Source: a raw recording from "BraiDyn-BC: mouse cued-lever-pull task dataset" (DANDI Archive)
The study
The collection links wide-field calcium imaging of mouse dorsal cortex to behaviour over 15 sessions in which 25 water-restricted, head-fixed mice learned to pull a lever with the right forelimb within 1 s of a tone and hold it for water.

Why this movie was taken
One of many routine recordings, not chosen for its content: awake male VG1-GC#116 (VGluT1-Cre::Ai162, 112 days), training day 9. GCaMP6s in excitatory neurons reports population calcium through the intact skull, not single cells. Left panel: blue-excited fluorescence, fixed contrast. Right panel: blue minus violet dF/F against each pixel's 25th percentile in this clip, -3.5% (black) to +17% (white); some blood-flow signal may remain on vessels. Olfactory bulbs top, visual cortex bottom, left hemisphere left. Clip 0-59.4 s, 199 frames, about 0.3 s each (9 raw frames averaged), so faster events are blurred. No scale. Tones (0.2 s): 3.9, 16.3 s (pull too short, no water); 26.7, 40.5 s (successful; water 27.0, 40.8 s). Pull bouts: 4.1-7.3, 10.1-10.9, 12.1-12.8, 16.6-18.2, 19.6-19.9, 22.8-23.4, 26.9-29.7, 32.0-33.0, 36.0-37.0, 40.8-46.2, 49.5-51.0, 54.1-55.0, 58.1-59.0 s. Licks: 4.0-4.9, 16.4-17.1, 26.9-27.6, 40.6-42.9, 49.4-50.5 s. Load-sensor body movement is highest at 42-46 s.

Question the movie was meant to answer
Does activity across the dorsal cortex change around tones, pulls, licks, water and body movement, and if so where and when?

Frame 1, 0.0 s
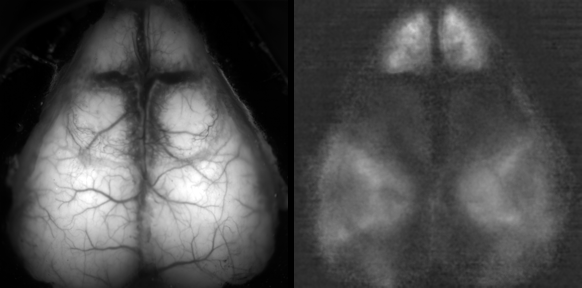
Excitatory neurons across both hemispheres of this awake mouse's dorsal cortex are being read out together. GCaMP6s brightens when spiking and synaptic input raise their calcium, so each pixel sums many cell bodies and processes, and the slow indicator outlasts the spikes. Behind the olfactory bulbs lie frontal and motor cortex, then somatosensory cortex further back and to the side, with retrosplenial cortex along the midline and visual cortex at the rear. Surface vessels and the midline sinus absorb light and appear dark in the raw fluorescence.

In a trained mouse, sound, forelimb commands, touch feedback, licking and reward should engage overlapping parts of this network. The left motor and forelimb areas are of special interest because the right limb pulls. The recording tests where and when they respond.

No tone, pull or lick has been logged yet, but the brain is not silent. Both bulbs are well above their own low reference level, probably reflecting sniff- or odour-driven input to mitral and tufted cells. Parietal and lateral cortex, probably mostly somatosensory, is moderately raised on both sides, while frontal and midline cortex sit near baseline. This near-symmetric pattern suggests spontaneous activity, perhaps whisking or small postural movements, or calcium left over from earlier activity.

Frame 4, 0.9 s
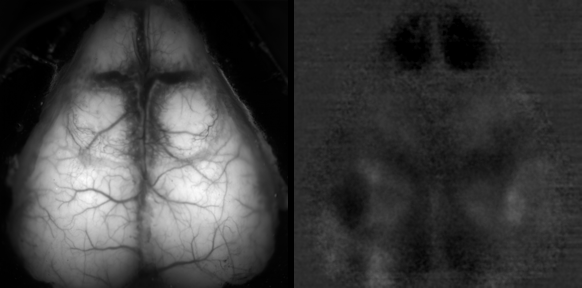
The raised activity seen at the start is subsiding: over about 0.9 s, parietal and lateral cortex falls back toward its low reference level on both sides, with no logged task event. Such a fall fits excitatory neurons firing less while GCaMP6s calcium clears. Body movement averages only 0.2 of the session mean over these first two seconds, so calcium left from earlier activity is likelier than a movement still under way.

The decline is uneven. A small lateral focus on the right, probably in or near whisker somatosensory cortex, stands out by 0.6 s and persists, while roughly the matching left area sinks below reference; a posterior left patch, probably visual cortex, also lingers. The hemispheres are thus less matched than at the start, perhaps because of one-sided whisker input.

Both olfactory bulbs dim at 0.3 s, hold, then drop together below reference between 0.6 and 0.9 s. The uncorrected fluorescence drops equally and the image does not shift, so motion or blood flow explains little. A pause or change in sniffing, with local inhibition of mitral and tufted cells, is the likelier cause, though the fall is abrupt for so slow an indicator.

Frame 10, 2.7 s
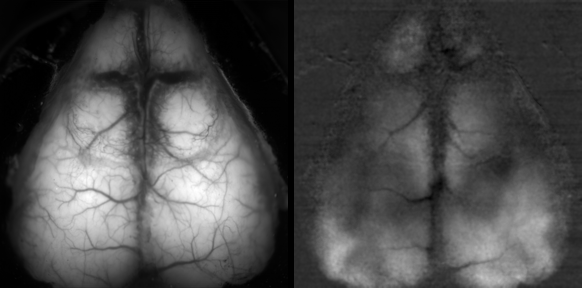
Excitatory neurons in the posterior cortex begin an uncued activation well before the first tone, so neither sound nor a logged pull explains it. Calcium rises at the rear of the right hemisphere by 1.5 s, joins on the left by 1.8 s and climbs steeply at 2.1-2.4 s, mostly over visual cortex; by 2.7 s it reaches forward into right lateral cortex. Frontal and medial motor cortex rises more gently from 1.2 s. The load sensor records above-average body movement from 2 s (1.6 times the session mean, against 0.2 before), so a postural movement with rising arousal, or eye and whisker movement, probably recruits these areas. The visual rise is also present in the uncorrected fluorescence, so the blood-flow correction did not create it.

Somatosensory cortex instead dips, deepest in a right anterior parietal patch, then partly recovers by 2.7 s; reduced input or local inhibition is possible. The bulbs stay low until 2.1 s, then rebound, left first. That trough is too long for a brief motion artefact and too strong in the uncorrected signal to be mostly blood flow. Blood flow probably does darken the vessels and midline.

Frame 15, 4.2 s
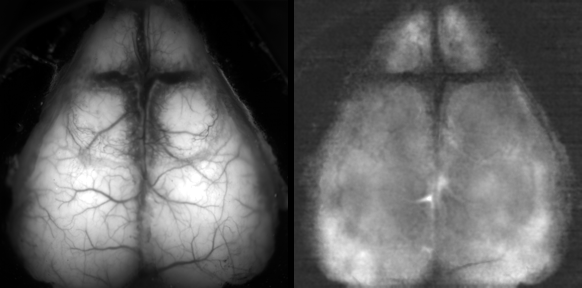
The tone, first licks and right-forelimb pull now coincide with a cortex-wide calcium rise. Posterior parietal and lateral cortex begin recovering by 3.9 s, then frontal, motor and somatosensory areas climb together by 4.2 s. Sound, movement commands, touch feedback and arousal probably all contribute, but they fall too close together to separate at this frame rate. Both hemispheres respond similarly, with no clear left forelimb bias yet.

Before this, the uncued visual activation peaked near 3.0-3.3 s and then eased, while lateral frontal cortex dipped on both sides at 3.0-3.6 s, so the earlier frontal rise did not spread outward. Both bulbs surged by 3.0 s, before the tone, consistent with renewed sniffing, and are dimmer by 4.2 s.

Vessels near the midline switch from dark to bright at 4.2 s without any shift of the whole image, so displaced blood is likelier than movement of the skull. The uncorrected fluorescence of lateral frontal cortex itself jumps by about 6% in this step while the violet-excited signal, inferred from the two panels, changes by about 1%. The nearly uniform rise is therefore probably mostly neural.

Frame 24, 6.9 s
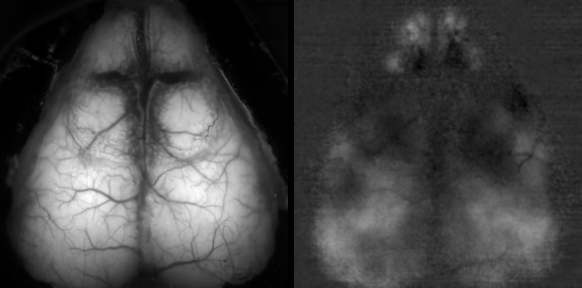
The pull now drives a patterned sensorimotor response, which then collapses although the pull bout is still under way. From 4.8 to 5.4 s, excitatory neurons in lateral frontal motor and somatosensory cortex brighten, and a focus in left parietal cortex, probably forelimb somatosensory cortex, outshines its right counterpart. This is the first left bias, fitting touch and proprioceptive input from the right limb. Paired far-lateral foci, probably mouth and face cortex, fit licking (4.0-4.9 s) and fade by 6.0 s.

Activity then shifts backward: by 6.0 s frontal cortex is falling while posterior-lateral cortex, probably visual and association areas, peaks. By 6.9 s motor and anterior somatosensory cortex are near or below reference, with only posterior areas still raised. Commands and sensory input therefore seem strongest early in the pull, with no water to prolong them. Vessels darken at 6.0-6.6 s, so delayed dilation may deepen this fall.

The bulbs surge at 6.0 s, then break into patches, perhaps as sniffing changes.

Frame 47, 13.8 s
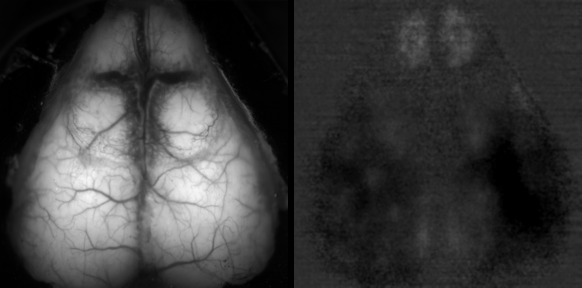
Excitatory neurons now pass through two waves of activity around untoned, unrewarded pulls. As the first pull ends, bulbs dip and parietal and posterior-lateral cortex briefly revives at 7.2-7.5 s, then fades. Right visual cortex, which had fallen with the rest, climbs anew from 9.0 s, reaching about 10% by 9.3 s while left visual cortex still declines. This is fresh one-sided activation, not a remnant of the pull, with no logged event. By 9.9-10.2 s, as a pull begins, motor, somatosensory and parietal areas rise on both sides. So early a rise with this slow indicator suggests preparation or arousal besides touch feedback, though the frame overlaps pull onset.

Frontal and midline cortex fall by 11.4 s. At 12.6 s, during the next pull, a parietal-somatosensory band brightens bilaterally without the expected left bias, so whole-body movement or whisking probably contributes. Far-lateral foci at 8.1 and 11.4 s occur without licks, weakening my earlier licking explanation.

By 13.8 s the cortex has quietened, with right lateral somatosensory cortex, probably whisker-related, far below reference. The uncorrected fluorescence dips equally, so withdrawn input or inhibition is likelier than blood flow. The bulbs peak at 12.6-12.9 s, perhaps with sniffing, then dim.

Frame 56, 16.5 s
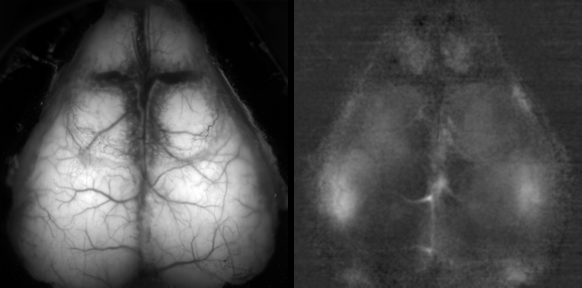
Excitatory neurons in paired lateral cortical areas activate before the second tone, so the tone cannot have started it. The left focus appears by 14.4 s and is bright by 15.6 s. The right one emerges within its trough at 15.0 s and nearly matches by 16.2 s. These foci probably lie in whisker somatosensory cortex, with neighbouring auditory cortex possible. The load sensor is almost silent at 14-16 s (0.1 of its mean), which argues against gross body movement. Whisking that began unevenly, or release from suppression, could explain the lag. Frontal-motor bands rise together to 15.6 s but weaken by 16.2 s, so they do not ramp into the pull.

At 16.5 s, with tone and licks and the pull about to begin or just starting, cortex rises broadly while both foci persist. Midline vessels flash bright again, as at 4.2 s. So abrupt a change, without any image shift, suggests displaced blood rather than slow dilation; it may add something to the broad rise, but the frontal increase is almost entirely in the calcium-dependent signal. Both bulbs, below reference by 15.0 s especially at their margins, recover centrally, perhaps with renewed sniffing.

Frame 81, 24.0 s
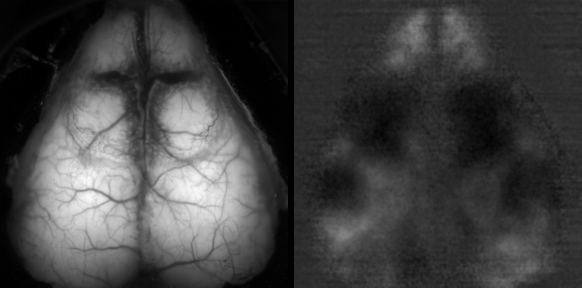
The second failed pull recruits excitatory neurons across the sensorimotor network, and the first trial's front-to-back sequence returns. By 17.7 s, lateral frontal motor, somatosensory and parietal areas are bright on both sides while midline cortex stays low. Far-lateral foci, probably mouth or face cortex, are strongest, especially on the right, shortly after licking. No clear left forelimb bias appears, so bilateral movement or arousal probably outweighs right-limb feedback here. By 18.9 s frontal cortex has faded while parietal cortex and a left posterior band, probably visual-association cortex, stay active. The brief 19.6-19.9 s pull does not revive the frontal response, but left parietal and lateral cortex recovers slightly by 20.1 s, more than the right. Cortex and bulbs are quiet at 21.6 s.

Another pull begins at 22.8 s with a weak, broad rise and faint midline-vessel brightening. The bulbs surge to about 7% by 23.4 s, and posterior-lateral cortex follows by 23.7 s, peaking just after release. By 24.0 s both are falling while motor cortex and parts of lateral somatosensory cortex sink well below reference. The uncorrected signal is low in frontal cortex too, so reduced input or inhibition is likelier there than delayed blood flow.

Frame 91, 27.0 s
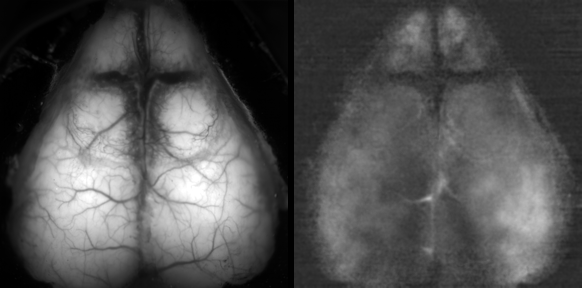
Excitatory neurons recover from their post-pull trough in a front-to-back order, then join a broad rise at the third tone. At 24.6 s the frontal trough is already lifting while the somatosensory one is at its deepest, most on the right. Paired frontal-motor foci appear by 24.9-25.2 s and strengthen by 25.5 s, as lateral foci emerge inside the trough, right first. The frontal foci then fade by 26.1 s as the lateral ones grow and spread backward by 26.4 s, right strongest. All this precedes the tone, much as before the second trial, and the load sensor is nearly silent at 24-26 s (0.1 of its mean). Whisking, anticipation or rebound from inhibition is therefore likelier than sound or gross movement.

At 27.0 s, with tone, licks, pull onset and water nearly coincident, most of cortex is raised, strongest in right posterior-lateral areas, with no left forelimb bias. Midline vessels, dark at 26.4-26.7 s, switch to bright again without image shift, so displaced blood probably contributes locally, and any reward response cannot yet be separated.

Both bulbs fall below reference by 24.9 s and rebound by 26.4 s, left first, perhaps with sniffing.

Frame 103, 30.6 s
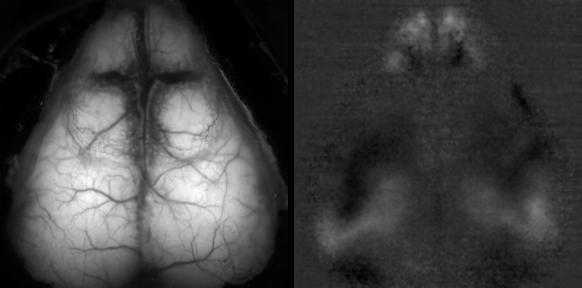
The rewarded pull recruits excitatory neurons in a bilateral sensorimotor network, which then fades from front to back. By 27.6 s lateral frontal motor and somatosensory cortex are bright, with paired far-lateral foci strongest and medial cortex spared. The midline vessels lose most of their extra brightness by 27.3 s, while licking continues, and this pattern outlasts them, so it is probably largely neural. The foci, probably mouth or face cortex, overlap licking and outlast it, partly through slow GCaMP6s decay. A discrete left anterior patch at 28.2-29.4 s hints at right-forelimb feedback, and at release (29.4-30.0 s) left forelimb-parietal cortex exceeds the right by about 2% dF/F.

Frontal cortex weakens by 28.8 s, about as long after pull onset as in the first, unrewarded trial, so my suggestion that water would prolong this activity gains no support. Lateral troughs, probably whisker cortex, open within still-active surroundings by 29.4 s. After the pull ends, somatosensory cortex falls to or below reference by 30.6 s, leaving posterior parietal-visual association bands. The blood-flow signal is largest near 29.4 s and mostly gone by 30.6 s, so inhibition or withdrawn input is the likelier cause.

The bulbs dip at 27.6 s, surge by 28.8 s and become patchy by 30.6 s, probably with changing sniffing.

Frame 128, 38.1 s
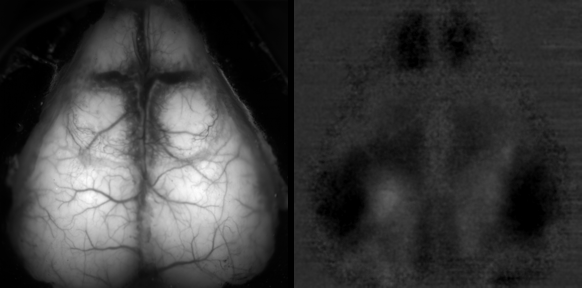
Excitatory neurons repeat much the same cortical cycle around two untoned, unlicked pulls, so neither tone, water nor licking is needed for it. Late in each pull (33.0 and 36.9 s), frontal-motor cortex is low while bilateral parietal and left posterior-lateral association areas are raised. Just over a second after each pull ends, lateral somatosensory cortex lies far below reference on both sides. The uncorrected fluorescence is low too and the inferred violet signal is not, so withdrawn input or inhibition is likelier than blood flow.

Midline vessels brighten briefly at each onset (32.1, 36.3 s), more weakly than at the toned pulls, so this flash needs neither sound nor licking.

The lead-ins differ. Cortex is mostly at or below reference just before the first pull, whereas by 35.7 s paired frontal-motor areas, a left lateral focus and posterior visual patches have risen before the second. Frontal recruitment is therefore not a dependable preparatory signal. Body movement alternates with the pulls, so a slow arousal or movement rhythm may drive both.

Left forelimb-parietal cortex exceeds the right at 33.0-33.3 s, and a left parietal focus outlasts its counterpart at 38.1 s, possible traces of right-limb feedback or release.

Both bulbs surge with each pull and sink between them, suggesting sniffing coupled to movement.

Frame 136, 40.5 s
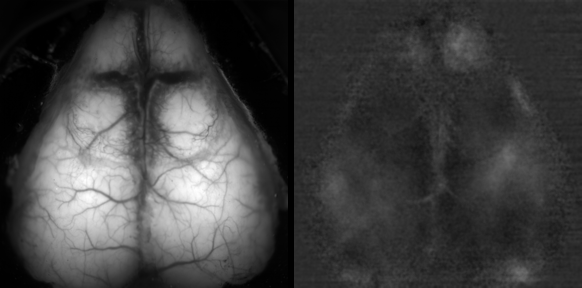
Excitatory neurons in paired frontal-motor areas and left lateral cortex rebound after the last pull, then mostly quieten before the fourth tone. The left parietal focus is gone by 39.0 s. As the left lateral trough refills, probably in whisker somatosensory cortex, it becomes an active focus that peaks with the frontal-motor pair near 39.6 s; part of the right trough persists until then. Similar foci appeared about 1.5-2 s after the preceding pulls ended, before the second and third tones. The load sensor is almost silent at 38-40 s. This favours recovery from suppression, or whisking tied to movement offset, over anticipation of sound or gross movement.

By 40.2 s these foci have faded, leaving a right posterior, probably visual, patch. At 40.5 s, as the tone sounds and licking starts but before the logged pull, a right lateral-parietal area brightens most, the wrong side for right-limb feedback. The cortex-wide rise has not yet come; earlier it appeared about 0.2-0.3 s after tone onset, close to pull onset. Midline vessels brighten faintly.

Both bulbs stay low through 40.2 s, then rebound, right most strongly, perhaps with renewed sniffing.

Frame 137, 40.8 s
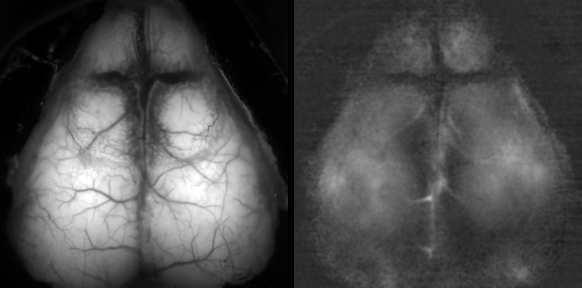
Excitatory neurons across frontal-motor, somatosensory and parietal cortex now rise together on both sides, within one 0.3 s step, as the pull begins and water arrives with licking under way. Lateral frontal-motor cortex climbs from near reference to about 5% dF/F. The right lateral-parietal area that led at 40.5 s is now matched by left parietal and far-lateral cortex. Its lead therefore looks like an early start to a bilateral response, perhaps from whisker or facial movement, and there is still no clear left forelimb bias. The rise follows tone onset by about 0.3 s, as at the earlier tones, but it also coincides with the pull.

Strips of medial cortex beside the midline and much of posterior cortex stay low, so recruitment is selective. The midline sinus and its branches brighten sharply, well above the tissue beside them and without image shift, suggesting that displaced blood adds to the signal there. Both bulbs are now raised, the right still ahead, probably with sniffing. Water coincides with pull onset, so reward cannot be separated.

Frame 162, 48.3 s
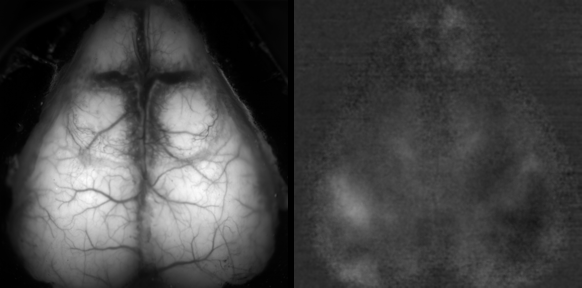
The long rewarded pull and vigorous body movement drive the excitatory network through two phases before it quietens. Lateral frontal-motor, somatosensory and far-lateral areas peak near 41.4 s on both sides, with a brief left forelimb-parietal lead (41.1 s) and medial frontal cortex spared, and remain active at 42.0-43.2 s. By 44.4 s, after licking stops, frontal and far-lateral activity has fallen to about a third of its peak, fitting mouth-related drive, although the pull continues. Paired parietal patches peak instead and persist at 45.9 s, spreading posterolaterally. Probably hindlimb-trunk somatosensory and neighbouring association cortex, they fit feedback from whole-body movement (42-46 s) better than right-forelimb input, being bilateral.

These patches fade by 47.1 s as movement ends, exposing lateral troughs. On the left, the fading parietal patch slides outward without a gap to become the lateral focus of 48.3 s, probably whisker cortex, with faint frontal-motor foci; the right trough persists. This is an offset-linked shift rather than a simple refilling.

Midline vessels stay bright to 42.9 s, when licking stops, but lose their contrast by 43.8 s, so gross movement alone does not explain them. Both bulbs are raised throughout the pull, apart from a dip at 43.2 s, then fade after 46.5 s.

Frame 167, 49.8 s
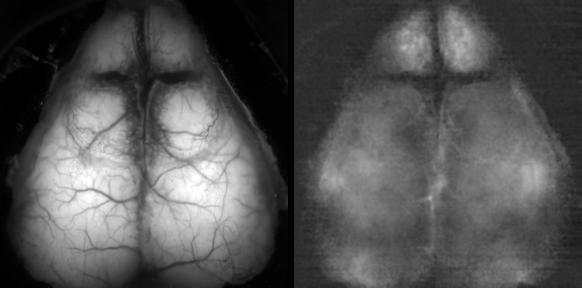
Excitatory neurons across most of dorsal cortex activate together as an untoned pull (from 49.5 s) and licking (from 49.4 s) begin, so neither tone nor fresh water is needed for this broad response. Before it, a right lateral focus, probably whisker cortex, refills its trough and joins the left one by 48.6-48.9 s while the load sensor is quiet. The frontal-motor pair peaks faintly near 48.6 s, then fades rather than ramping into the pull.

At 49.5 s cortex jumps within one step. By 49.8 s far-lateral foci, strongest on the right, lie slightly forward of the earlier left focus, fitting face or mouth cortex during licking. Somatosensory cortex is raised on both sides, while medial frontal patches stay low. A left anterior parietal patch only hints at right-forelimb feedback.

Midline vessels brighten again, as at the four toned, licked pulls and more weakly at the untoned, unlicked ones (32.1, 36.3 s). Displaced blood at movement onset explains this better than sound.

The left bulb sinks below reference at 48.6 s, but both rise by 49.2 s, just before the logged licks, perhaps with sniffing.

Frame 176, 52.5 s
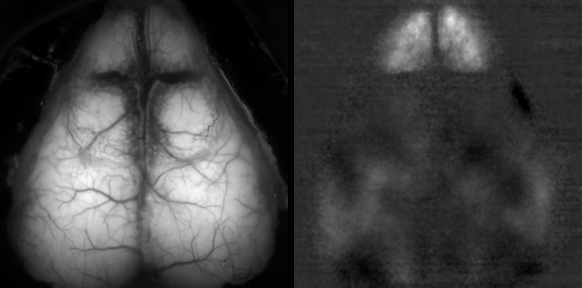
Excitatory neurons complete the untoned, licked pull with the familiar front-to-back decline, so this sequence again needs neither tone nor fresh water. By 50.4-50.7 s the broad onset has sharpened into bilateral lateral frontal-motor, somatosensory, parietal and far-lateral activity, with medial cortex spared. Frontal cortex fades from 51.0 s, as the pull ends, and is weak by 51.6 s. A left parietal focus, probably forelimb somatosensory cortex, then outshines its right counterpart two- to fourfold (10.8 against 5.1% dF/F at 51.6 s, 9.8 against 2.3% at 51.9 s) and lingers at 52.2 s. During the pull the right side was slightly stronger, so this bias fits right-limb feedback from lever release better than the pull itself.

Midline vessels lose their brightness between 50.7 and 51.0 s, as licking and the pull both end. Loss also followed licking at the fourth tone but came during licking at the first and third, so the link to licking is loose.

By 52.5 s lateral somatosensory troughs open on both sides, with a right anterior parietal one, while posterior visual cortex also sinks below reference; reduced input, inhibition or delayed blood flow could contribute. Both bulbs stay high, outlasting the cortical response, perhaps with continued sniffing.

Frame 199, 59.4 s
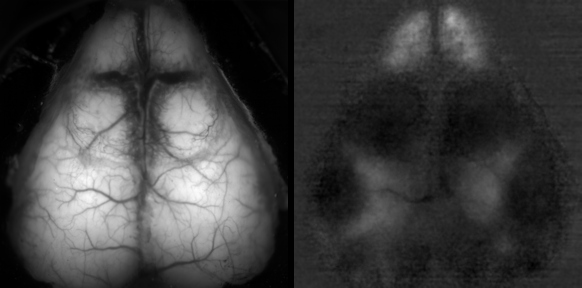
Excitatory neurons repeat the pull-linked cycle around two final untoned, unlicked pulls, confirming that it needs neither cue, water nor licking. Before the first, right lateral and posterior visual patches are raised at 53.7 s. Late in that pull (54.9 s), bilateral somatosensory-parietal cortex is active while frontal cortex is low. After release, the left parietal focus stands out at 55.5-55.8 s (about 5% dF/F against 0-1% on the right), with paired far-lateral foci but no licks. This repeats the left bias that followed the previous release. By 57.0 s broad parietal troughs and faint frontal-motor patches resemble the earlier offset-linked rebound.

Near the next pull's onset (58.2 s), a left parietal focus outshines a more lateral right patch, fitting right-limb feedback or preparation. By 59.4 s, just after release, frontal-motor and lateral cortex lie far below reference beside active parietal bands; inhibition, withdrawn input or blood flow could contribute.

Midline vessels brighten at the first pull's onset (54.0-54.3 s) and again from 55.5 to 58.2 s, through a near-motionless interval, so neither licking nor body movement is required. Both bulbs are high late in or just after each pull and sink deeply between them, supporting movement-coupled sniffing.

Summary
Excitatory neurons in this awake mouse's cortex run through a recurring, mostly bilateral cycle linked to forelimb pulls. GCaMP6s reports their summed calcium, which outlasts spiking. Near strong pull onsets, much of cortex rises within 0.3-0.6 s (4.2, 16.5, 27.0, 40.8, 49.5 s). Activity then sharpens into lateral frontal-motor, somatosensory and far-lateral areas while medial frontal cortex is spared. Frontal activity fades first, leaving parietal and posterior-lateral areas active (6.9, 30.6 s), probably through movement feedback and association input. The long rewarded pull, with vigorous body movement, prolongs bilateral parietal activity to about 46 s. Lateral somatosensory cortex often sinks afterwards, then partly rebounds. Untoned pulls mostly produce weaker versions. Visual cortex also activates without a logged pull (1.5-3.3 s, with body movement; right side only, 9.0-9.9 s). The opening pattern closely resembles frames late in or just after pulls (12.9, 23.4, 30.0 s) while the mouse is still, so it is probably the tail of earlier movement.

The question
The movie answers this partly. Activity clearly changes around pulls: broad onset (27.0, 40.8 s), lateral sensorimotor recruitment (4.8-5.4, 17.7, 27.6 s), then posterior persistence and frontal or lateral troughs (6.9, 30.6, 59.4 s). Untoned pulls at 32-37, 49.5 and 54-59 s show that neither tone nor water is required. Body movement is a strong correlate: across 2 s bins, forelimb-parietal activity follows the load sensor (r about 0.8), visual cortex hardly (0.2). The same mouse at rest, without tones or licks, shows this too (0.9), so much of the task response may be movement-related. Far-lateral foci accompany licking but also occur without it (8.1, 55.8 s). A left forelimb-parietal bias is not consistent at pull onset but follows release on average, most clearly at 51.6-51.9 and 55.5-55.8 s. Tone, licking, pull onset and water overlap too closely to separate. In another mouse, a missed tone with licking but no pull was still followed by a broad rise. Vessel signals contaminate the midline at onsets, but the broad rise is mostly absent from the inferred violet signal. Four tones and two rewards are too few for averaging.

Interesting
First, lateral somatosensory troughs are deepest about 1.2-1.5 s after release and often refill or become foci about 0.5-1 s later (24.9-26.4, 38.7-39.6, 48.6-48.9 s on the right), while the mouse is still. At most of these troughs the uncorrected signal falls too, so blood flow is an unlikely main cause. This could be recovery from inhibition or whisking that resumes when movement stops. Whisker video and recordings from inhibitory neurons would test it.

Second, the bulbs are high during or just after pulls and low between them (about 4.5 against 0.5% dF/F) and follow body movement (r about 0.8). In head-fixed awake mice, mitral and tufted cell calcium follows sniff timing (PMC3610170), so sniffing coupled to movement is the likely link. The largest bulb falls are not blood flow. Nasal airflow recording, an odour-free air stream and a calcium-insensitive fluorophore control would help.

Third, midline vessels brighten abruptly at many onsets, most in licked pulls (4.2, 27.0, 40.8, 49.5 s), but also at unlicked ones (32.1, 36.3, 54.3 s) and as strongly in the resting recording without licks. They do not brighten during peak body movement. The image does not shift, so displaced venous blood is likelier than motion or neuronal calcium; I am fairly sure. The full violet channel and blood-flow imaging could confirm this.

